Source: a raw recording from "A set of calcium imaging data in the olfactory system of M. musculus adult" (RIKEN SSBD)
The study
In vivo two-photon GCaMP imaging at successive stages of the adult mouse olfactory system (sensory neuron cell bodies, their axon terminals in glomeruli, mitral/tufted cells), comparing activity during nasal airflow and during odors at several dilutions.

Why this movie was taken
It is one trial of a concentration series that also includes a blank, other 'Pna' dilutions and octylamine. The odor here is 'Pna' (probably phenethylamine) 1:900, read from the file label. The mouse is tracheotomized, with artificial sniffing, one cycle per 0.6 s (inferred). GCaMP3 reports calcium in mitral/tufted cells, inferred to be dendrites in glomeruli. Both panels show the same 509 x 24 µm strip, 0.66 µm per pixel. Top: gray fluorescence, fixed contrast, lightly smoothed. Bottom: blurred dF/F against the 37-42 s mean; black no change, red +30%, yellow +80%, white +150% or more, blue -25%, cyan -50%. The 377 frames, each the mean of 3 scans, are 0.106 s apart and cover 37.0-76.9 s of a 77 s recording. Stimulus times are unknown; no breathing trace is supplied. Motion and bleaching are uncorrected, so tissue shifts can also alter dF/F.

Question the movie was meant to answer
Does mitral/tufted calcium change during this odor trial, where along the strip, when and in which direction, and does it follow the sniff cycle?

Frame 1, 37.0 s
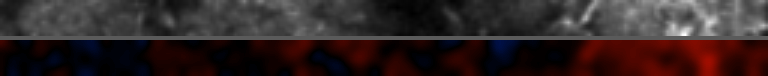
Mitral and tufted cells are the olfactory bulb's output neurons. Each normally sends a primary dendrite into one glomerulus, where axons of sensory neurons sharing one odorant receptor release glutamate onto it. Periglomerular and short-axon cells shape this input and can suppress it, so an odor may raise calcium in some glomeruli and lower it in others. Nasal airflow alone can also drive sensory neurons, some of which respond mechanically, giving these cells a rhythm locked to the sniff. Here artificial sniffing sets that rhythm at about 0.6 s per cycle, and the trial asks how probable phenethylamine at 1:900 alters it.

GCaMP3 shows finely textured patches, probably dendritic tufts in several glomeruli, separated by dim gaps that may be juxtaglomerular space or vessels. The brightest tuft region, spanning roughly 120 µm at one end of the strip and bordered by a thin bright process, already sits slightly above its own 37–42 s mean, by roughly 5–15%. Elsewhere calcium is near that mean, with weak, patchy deviations that look like noise. The bright territory is therefore probably active before any identified odor response, perhaps at a sniff-driven peak or in a spontaneous burst; one frame cannot separate these, or exclude a small tissue shift.

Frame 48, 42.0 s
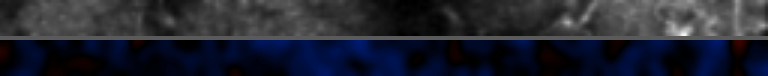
The mitral and tufted cells show no sustained odor response yet, but their tuft calcium already oscillates with a period of 0.60 s, matching the inferred sniff. The raised calcium in the brightest territory was the first crest: it is back at its mean within 0.3 s and crests again about every 0.6 s, swinging roughly 5% either side. The middle region's margin toward the broad gap swings slightly more and runs about 0.14 s ahead, a quarter of a cycle. The far-end tufts run about 0.1 s ahead of that margin, while the dim tufts before the bright process barely oscillate.

A blank trial of the same series has the same rhythm and order, so odor is not needed. Airflow-driven input probably reaches glomeruli at different sniff phases; in other anesthetized mice, sensory terminals and mitral/tufted cells also lock to the sniff without odor (PMC7378796). Staggered crests argue against bleaching or uniform brightness changes. Tuft outlines barely move sideways, though small focal shifts remain possible.

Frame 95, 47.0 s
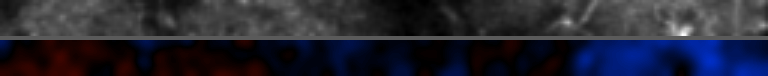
The mitral and tufted cells still show no sustained odor response; their tuft calcium keeps cycling every 0.60 s. In the brightest territory it is low at 42.7 s, near or slightly above its mean at 43.0 and 43.7 s, low again by 44.5 s and back up by 44.9 s. At 47.0 s it is about 10–15% down across most of that territory, slightly deeper than earlier troughs. The margin crests at 42.8 and 45.3 s and is low at 43.8, 44.4 and 46.2 s, consistently about a quarter of a cycle ahead.

Beneath the rhythm, crests and troughs in both regions slide down by several percent, while far-end tufts hold their level. The blank trial sags similarly, so this is probably bleaching or slow adaptation of airflow-driven input rather than odor suppression, and the 47.0 s dip is mostly one more trough. The regular stagger favors airflow reaching glomeruli at different phases, possibly shaped by local inhibition, over independent bursts. Sniff-locked focal movement could still contribute a little.

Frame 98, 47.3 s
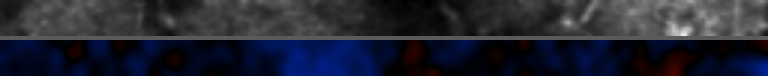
The mitral and tufted cells swing through about half a sniff cycle here, with glomerular territories moving in opposite directions because they cycle at different phases. Tuft calcium in the brightest territory recovers from its trough, about 11% below the mean on average: the deficit roughly halves within 0.1 s, and by 47.3 s most of the territory is near its mean, with a slight rise around its brightest spot. Meanwhile the middle tufts and those at the far end go from slightly raised at 47.0–47.1 s to slightly lowered, most strongly, by roughly 10%, along the middle region's margin toward the dim gap.

This quick recovery shows that the 47.0 s dip was not sustained odor suppression. The exchange fits airflow-driven input arriving at different phases, perhaps sharpened by periglomerular inhibition. Swings this fast are within GCaMP3's reach, since its signal decays in about 0.2 s in beating heart cells (PMC4630588), and sniff-locked sideways movement is below 0.05 µm; axial movement is unmeasured. No odor response is evident.

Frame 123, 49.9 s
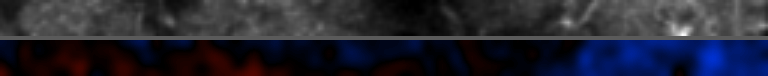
The mitral and tufted cells continue their sniff-paced rhythm around a slowly sinking level in the brightest tuft territory. Its troughs at 48.1, 48.7 and 49.9 s lie about 5–15% below its mean, averaging 7–10%, with a crest between each pair. The near half of the middle region rises at 47.7 and 49.5 s, again about a quarter of a cycle ahead. Opposed territories are therefore too simple a picture: a quarter-cycle stagger lets both rise together briefly, as at 47.7 s.

After the crest at 47.8 s the bright territory no longer clearly exceeds its mean; its next crests stop 1–4% short. The middle region's margin has sunk by a similar amount while the far-end tufts have not. The blank trial shows nearly the same regional sag by this time, so odor-driven inhibition is unlikely. Bleaching or slow adaptation of airflow-driven input would fit, and a small focal drift is possible. No odor response is established.

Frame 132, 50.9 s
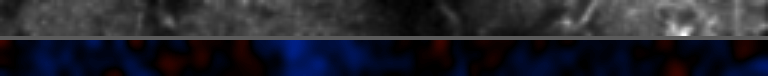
The mitral and tufted cells complete more than one sniff-length cycle here, closely sampled enough to show the order in which glomeruli are driven. Tuft calcium in the brightest territory averages about 10% low at 49.9 s, nears its mean by 50.2 s, is low again at 50.4–50.6 s and recovers at 50.8 s. Its troughs and recoveries are each roughly 0.6 s apart. The middle tufts run ahead: their side toward the broad dim gap falls at 50.3–50.4 s, recovers while the bright territory is lowest, and begins dipping again at 50.9 s. Far-end tufts also alternate weakly.

This staggered order favors airflow-driven input reaching glomeruli at different sniff phases, possibly shaped by periglomerular inhibition. Sniff-locked focal movement is a weaker rival, since sideways motion at the sniff rate is below 0.05 µm and depth changes cannot easily stagger the crests.

The returns to the mean argue against strong lasting suppression of the bright territory, although it barely exceeds that mean. No sustained odor response is evident.

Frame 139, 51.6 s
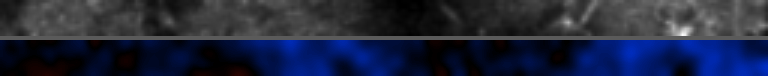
The mitral and tufted cells of the brightest territory miss an expected sniff-paced recovery, so their tuft calcium stays low for more than one cycle. It falls by 51.0–51.1 s and, apart from a slight easing at 51.3–51.4 s when a return toward the mean was due, remains down, averaging about 12% below the mean by 51.6 s. The small brightest spot alone stays nearer its mean.

The middle tufts keep cycling: their side toward the broad gap is low at 51.0 s, recovers by 51.2 s and is low again by 51.6 s. Airflow-driven input therefore probably continues, while the bright territory receives less excitation or more periglomerular and short-axon inhibition during this one sniff. The blank trial has a normal crest here, and no other trial compared loses it as completely, so the omission is probably a spontaneous fluctuation. One missed recovery does not establish odor-driven suppression, and local focal drift could also contribute.

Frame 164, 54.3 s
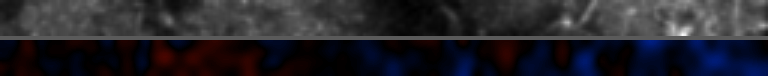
The mitral and tufted cells keep their sniff-paced rhythm in both main territories, but the brightest one now cycles entirely below its mean. Its pulses resume at 52.0–52.1 s and recur about every 0.6 s, with crests near 5–6% down and troughs near 10–13% down, so brief recoveries do occur, smaller than before. By 54.4 s the crest is back within about 2% of the mean. The middle region's margin swings steadily throughout, low at 51.6, 52.2 and 53.3–53.4 s and back near its mean between.

The bright territory therefore still answers each sniff, with less excitation or more periglomerular and short-axon inhibition for about 3 s. The blank trial also sags by now, though less and with fuller pulses, so part of this is slow decline common to trials and part is probably spontaneous in this one. Local focal drift remains possible. No excitatory odor response appears.

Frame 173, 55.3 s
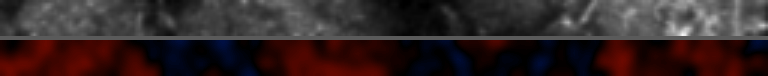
The mitral and tufted cells of three glomerular territories raise tuft calcium together at 55.3 s, breaking the staggered rhythm. Until then the rhythm held: the middle tufts' margin toward the broad gap fell about 11% below its mean at 54.6 s, nearly recovered by 54.8 s and fell again to about 9% down by 55.1 s, while the bright territory was low at 54.7–54.8 s and near its mean by 55.0 s. Within 0.1 s that margin, the far-end tufts and much of the bright territory then rise to roughly 5–10% above their means, when matched earlier phases predict a low bright territory.

A shared, off-phase rise could be the start of odor-driven excitation; the blank trial has no such rise at this time, which makes a mere airflow effect unlikely. The middle region's near half does not join in, which argues against uniform brightening, but focal movement remains possible. The crests at 54.4 and 55.0 s came back close to the mean, so the bright territory's downward shift was not lasting. One moment cannot establish an odor response.

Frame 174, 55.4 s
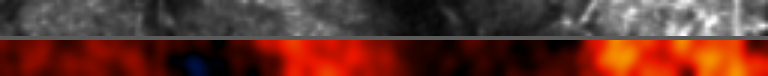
The mitral and tufted cells of the brightest territory now show a strong shared calcium burst, the start of odor-driven excitation in this trial. Within 0.1 s their tuft calcium climbs from about 5% to about 40% above its mean on average, and near 60% in two patches, one beside the bright process, far beyond any earlier sniff-paced swing. The middle region's margin rises to about 25–35%, the far-end tufts reach about 15%, the middle region's near half remains close to its mean, and a thin process in the gap beside it just begins to lift.

Such graded recruitment fits sensory neurons with different receptors releasing different amounts of glutamate into their glomeruli. The 55.3 s rise now looks like the leading edge of this burst, and focal movement is a weak explanation: the same tufts brighten in place. A spontaneous burst is unlikely, because trials at 1:100 and 1:2700 show the same onset within about 0.1 s and the blank shows none. The weak rise in the dim areas may be scattered light or neuropil.

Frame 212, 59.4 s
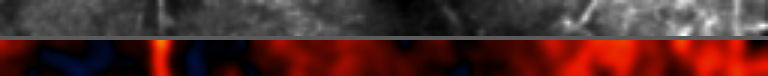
The mitral and tufted cells sustain a sniff-paced odor response for the whole interval. Tuft calcium in the brightest territory peaks at 55.6 s, then highest at 56.1 s, about 90% above its mean and 120% in its strongest patches. It keeps pulsing every 0.6 s, and its crests decline to about 63% at 57.3 s and 48% at 59.1 s; 59.4 s, near 25%, is a trough. The middle region's margin pulses too, cresting near 40% and falling to 33% by 59.1 s, and the bright territory's lag behind it shrinks from about 0.14 to 0.04 s, so odor-driven volleys reach both almost together. The blank shows no such rise.

The near half stays close to its mean and the far-end tufts rise only briefly. The thin process in the gap between them reaches 40–70% by 56.0 s and is still 35–50% up at 59.4 s; it is probably a dendrite whose responsive glomerulus lies outside the strip. Tufts just before the bright process rise smoothly to about 30% with little sniff modulation. Falling crests fit adaptation or growing inhibition.

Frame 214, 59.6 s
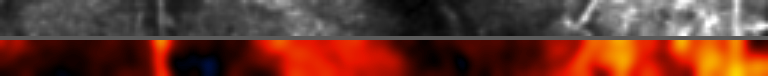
The mitral and tufted cells receive another sniff-timed pulse of excitation, so odor is probably still driving them about 4 s after onset. Within 0.2 s, tuft calcium in the brightest territory climbs from about 25% to 45% above its mean on average, reaching 60–65% in the patches that led the first burst. The middle region's margin rises from about 13% to 30%, below its first crests near 40%, while its near half and the far-end tufts barely lift.

The rise comes seven 0.6 s cycles after the 55.3–55.4 s onset, with a pulse in every cycle between, so each inhalation probably delivers a fresh volley of sensory glutamate.

The thin process stays about 35–50% up, and the tufts just before the bright process hold near 20%, so brightening is not uniform; both may receive slower or more tonic input. In awake mice, one odor can give sniff-locked glutamate signals in some glomeruli and tonic ones in others (PMC8059884).

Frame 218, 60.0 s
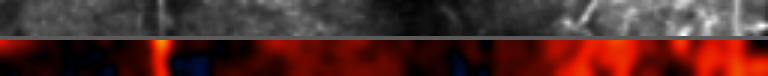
The mitral and tufted cells complete one more sniff-length pulse on top of sustained odor excitation, here sampled finely enough to follow its whole shape. Tuft calcium in the brightest territory peaks at 59.7 s, about 70% above its mean in the strongest patches, then falls to roughly 25–40% by 60.0 s, near its 59.4 s level. The middle region's margin falls more completely, from about 30% at 59.6–59.7 s to about 12%, and begins its decline slightly earlier. The far-end tufts slip back toward their mean.

Trough to trough takes about 0.6 s, so each inhalation probably delivers a volley of sensory glutamate that then wanes, perhaps helped by periglomerular inhibition. The last few troughs have been equally high, so the early decline of the response has nearly levelled off. The thin process stays about 35–55% up, consistent with steadier input and against uniform dimming. A fall over 0.3 s is within GCaMP3's reach, so movement need not be invoked, although a small focal contribution is possible.

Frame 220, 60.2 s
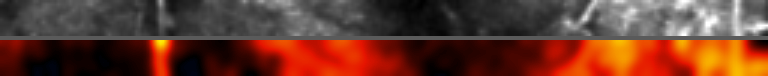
The mitral and tufted cells begin the next sniff-length pulse, continuing the regular modulation of the odor response. Within 0.2 s, tuft calcium in the brightest territory climbs from about 25% to 45% above its mean on average, reaching 60–65% again in the patches that led the first burst. The middle region's margin rises with it, from about 12% to 30%. Both upstrokes come about 0.6 s after the previous ones and reach similar levels, so each inhalation probably brings a fresh volley of sensory glutamate, with little adaptation between these two.

The far-end tufts and the dim tufts before the bright process stay almost unchanged, arguing against uniform brightening. The thin process also rises, to roughly 75% at its brightest part, so my idea that it receives steadier input was probably too strong; it may follow the sniff with shallower swings. Sniff-locked focal movement could still add slightly to so fast a change.

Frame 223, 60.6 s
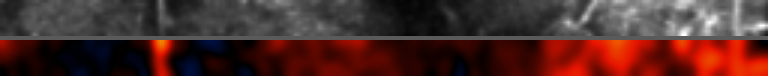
The mitral and tufted cells let this sniff-length pulse run down, keeping the 0.6 s pace of the odor response. Tuft calcium in the brightest territory crests at 60.2 s, then eases to about 25% above its mean on average by 60.6 s, between 10% and 40% across its tufts, and is still falling. The middle region's margin falls more completely, from about 30% to 11%. Each volley of sensory glutamate probably ends slightly earlier there, or periglomerular inhibition curtails it more strongly, while calcium in the bright territory never clears between sniffs.

The thin process falls from about 75% to 50% at its brightest part, which supports shallow sniff-following rather than steady input. The far-end tufts and the middle region's near half return to their means without going clearly below, so there is no evidence of lateral inhibition of these neighbors at this moment. Focal movement could still slightly deepen these falls.

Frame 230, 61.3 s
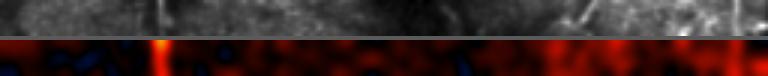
The mitral and tufted cells complete another sniff-length pulse, but their excitation falls further afterward, so the odor response is probably ending. Tuft calcium in the brightest territory bottoms near 20% at 60.7 s, crests at 60.9 s at about 40% above its mean and 60% in its strongest patches, is already falling at 61.1 s, and drops to about 12% by 61.3 s, well below the preceding troughs. The middle region's margin begins rising slightly earlier, crests near 28% at 60.9 s, and again falls first, almost to its mean.

This crest is modestly lower than the preceding ones, near 45–48%, so each sniff still recruited these glomeruli while the calcium left between sniffs cleared. Adaptation, growing periglomerular inhibition or odor offset could explain the change. The thin process stays about 30–55% up, so its cell's calcium outlasts that of the tufts, which argues against uniform dimming. Focal movement could still slightly exaggerate the swings.

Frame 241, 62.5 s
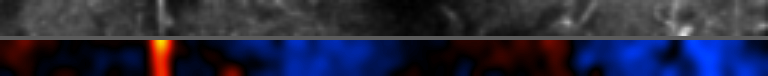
The mitral and tufted cells lose their odor excitation and sink below their pre-odor calcium level. The brightest territory misses its next full pulse: at 61.5 s its tufts average only 11% up and patchy, while the middle region's margin makes one more sniff-timed rise to about 20%, then drops near its mean by 61.9 s. Neither region shows the pulse due around 62.1 s. By 62.5 s calcium averages about 14% down across the bright territory and reaches 25% down in places, its deepest dip yet, and about 13% down in the margin.

The fall at 61.3 s therefore looks like the end of the response, probably at odor offset. Periglomerular and short-axon inhibition could carry calcium below baseline, as could reduced sensory release of glutamate, since the baseline itself included airflow-driven input. Within the bright territory the tufts excited most tend to fall most, while the far-end tufts change little. The thin process climbs back to about 70% up, so its cell is still excited and uniform dimming fails.

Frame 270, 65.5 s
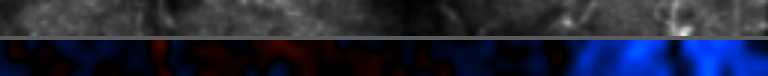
The mitral and tufted cells of the brightest territory remain suppressed for 3 s after the odor excitation and nearly stop following the sniff, while the middle region's margin resumes its rhythm. Tuft calcium in the bright territory averages about 15–18% down, up to 27% in places, and its 0.6 s swing shrinks about tenfold from the early baseline, to 0.4%. The blank trial keeps a 5–6% swing here, so this is an odor aftereffect. Lasting local inhibition could do it; reduced sensory release is also plausible, since suppressed mitral/tufted calcium elsewhere nearly always accompanied suppressed glutamate input (PMC8059884).

The margin pulses again from 62.7 s; its crests climb from about 6% below to 6% above its mean by 65.1 s, and its troughs rise more slowly. Airflow therefore probably continues.

The thin process holds until about 63.2 s, then falls almost to its mean by 64.7 s, so its cell's late excitation ends. Bleaching cannot explain so local and sudden a deficit, and tuft outlines barely move.

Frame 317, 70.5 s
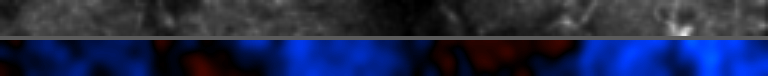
The mitral and tufted cells of every rhythmic territory stop cycling at about 70 s, so the artificial airflow has probably stopped. Until then the middle region's margin swings regularly, cresting 8–12% above its mean and dipping 5–7% below. Its last crest comes at 69.9 s; calcium then falls without the next pulse, to about 16% down by 70.5 s, as the far-end tufts slip about 7% down. The blank trial and the other trials of the series lose their rhythm at this same moment, which rules out an odor effect or a chance pause.

The bright territory stays about 16–19% down throughout, 8 s after its excitation ended, with only a 1–2% sniff swing returning. When airflow stops it sinks only a few percent more, so the odor had already removed most of its airflow-driven calcium. The blank territory is also below its starting level before the stop, but by less and with a full rhythm, so slow drift explains only part of the deficit. The thin process stays near its mean, so no late odor excitation remains evident.

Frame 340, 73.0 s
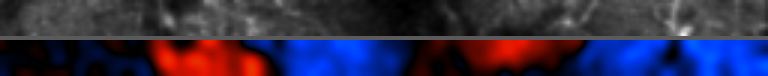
The mitral and tufted cells settle into opposed states without the sniff rhythm, as expected if airflow remains off. The middle region's margin and the bright territory hold about 19% below their means, having lost airflow-driven excitation. The middle region's near half, which barely joined the odor response, climbs to about 18% up by 71.9 s and 22% by 73.0 s, up to 35% in patches, with a small dip near 72.5 s. Dim tufts before the bright process reach about 14%, and the far-end tufts fall about 9% before returning to their mean.

The same fall in the margin and rise in the dim tufts occur in the blank, so airflow loss explains them, perhaps by releasing some glomeruli from inhibition. The near half differs: around 73 s it averages about 1% up in the blank, 14% at 1:2700, 20% here and 60% at 1:100. Its rise is therefore probably an odor aftereffect unmasked when airflow stops, although these are single trials. Sideways shift is under 0.3 µm; a small focal shift remains possible but would not easily follow dose.

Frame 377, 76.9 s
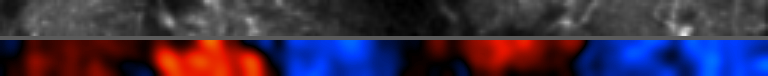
The mitral and tufted cells hold their opposed states to the end of the recording, still without the sniff rhythm, and the far-end tufts slowly join the raised group. Far-end calcium climbs from its mean to about 9% up by 75.7 s, dips to 4% near 76.0–76.3 s and peaks near 13% at 76.7 s. The middle region's near half edges up to about 30%, over 40% in its brightest patches, the dim tufts before the bright process average about 17% up, and the margin and bright territory remain about 19–20% down.

This plateau fits a lasting loss of airflow-driven excitation in some glomeruli, with others slowly released from inhibition. Slow, irregular ripples replace the 0.6 s swing. The near half's larger rise than in the blank keeps a delayed odor aftereffect likely; tuft outlines barely move.

Overall, the trial shows odor excitation from about 55.3 to 61.6 s, strongest in the bright territory and sniff-paced throughout, then suppression there with almost no sniff rhythm, and finally a probable airflow stop near 70 s that reorganizes every territory.

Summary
Mitral and tufted cells send dendritic tufts into glomeruli, where sensory neurons excite them and local interneurons can inhibit them. GCaMP3 followed that balance in several probable glomerular territories. From 37 to 55 s, tuft calcium swung about 3–6% either side every 0.60 s, the middle margin about 0.14 s ahead of the brightest territory, above a slow sag also seen in a blank trial. At 55.3 s calcium jumped. The brightest territory peaked at 56.1 s, about 90% above its mean and 120% in patches, and the margin near 40%, while the middle region's near half barely responded. Sniff-length pulses rode on this excitation throughout, until it ended around 61.6 s. The brightest territory then fell about 15–19% below its mean and nearly lost its rhythm, while the margin recovered by about 65 s. A thin process outlasted the tufts, fading between 63.2 and 64.7 s. At about 70 s all rhythm stopped, here and in every trial compared, including the blank. Artificial airflow had probably ended; the opposed regional changes that followed are mostly its consequence.

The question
Largely answered. Calcium rose strongly in the brightest territory, moderately in the middle margin and one thin process, briefly at the far end and little in the near half (55.3–61.6 s; 55.4, 56.1 and 59.4 s show it). It then fell below baseline in the brightest territory (62.5–70 s). Calcium followed a 0.60 s cycle before and during odor; afterward the margin kept it, while the brightest territory almost lost it. Odor origin is well supported: trials at 1:100 and 1:2700 start at the same moment, and the blank shows no rise. No breathing trace exists, so the link to sniffing is inferred from the period and the common stop. Sniff-locked sideways movement is below 0.05 µm; focal movement is unmeasured.

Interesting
1. After the odor the most excited territory stayed low and nearly stopped following the sniff (swing 0.4%, against 5–6% in the blank), close to its level without airflow. Reduced sensory release or lasting inhibition could explain it; elsewhere, suppressed mitral/tufted calcium usually accompanied suppressed glutamate input (PMC8059884). I am confident of the effect, unsure of its cause. Imaging sensory terminals together with tufts, with GABA receptor block, would separate these.

2. When airflow stopped, the middle region's near half rose, and around 73 s it rose more after stronger odor: about 1% in the blank, 14% at 1:2700, 20% here, 60% at 1:100. It is probably a separate glomerulus with a delayed odor aftereffect masked by airflow. These are single trials, so confidence is moderate. Repeats, with airflow stopped at different times after odor, would test it.

3. Odor changed timing: the brightest territory lagged the margin by about 0.14 s at baseline but only 0.04 s during odor, as at the two other dilutions and not in the blank. Odor-driven volleys may arrive more synchronously than airflow-driven input. Confidence is moderate, given 0.1 s frames. Faster scanning with recorded airflow would test it.

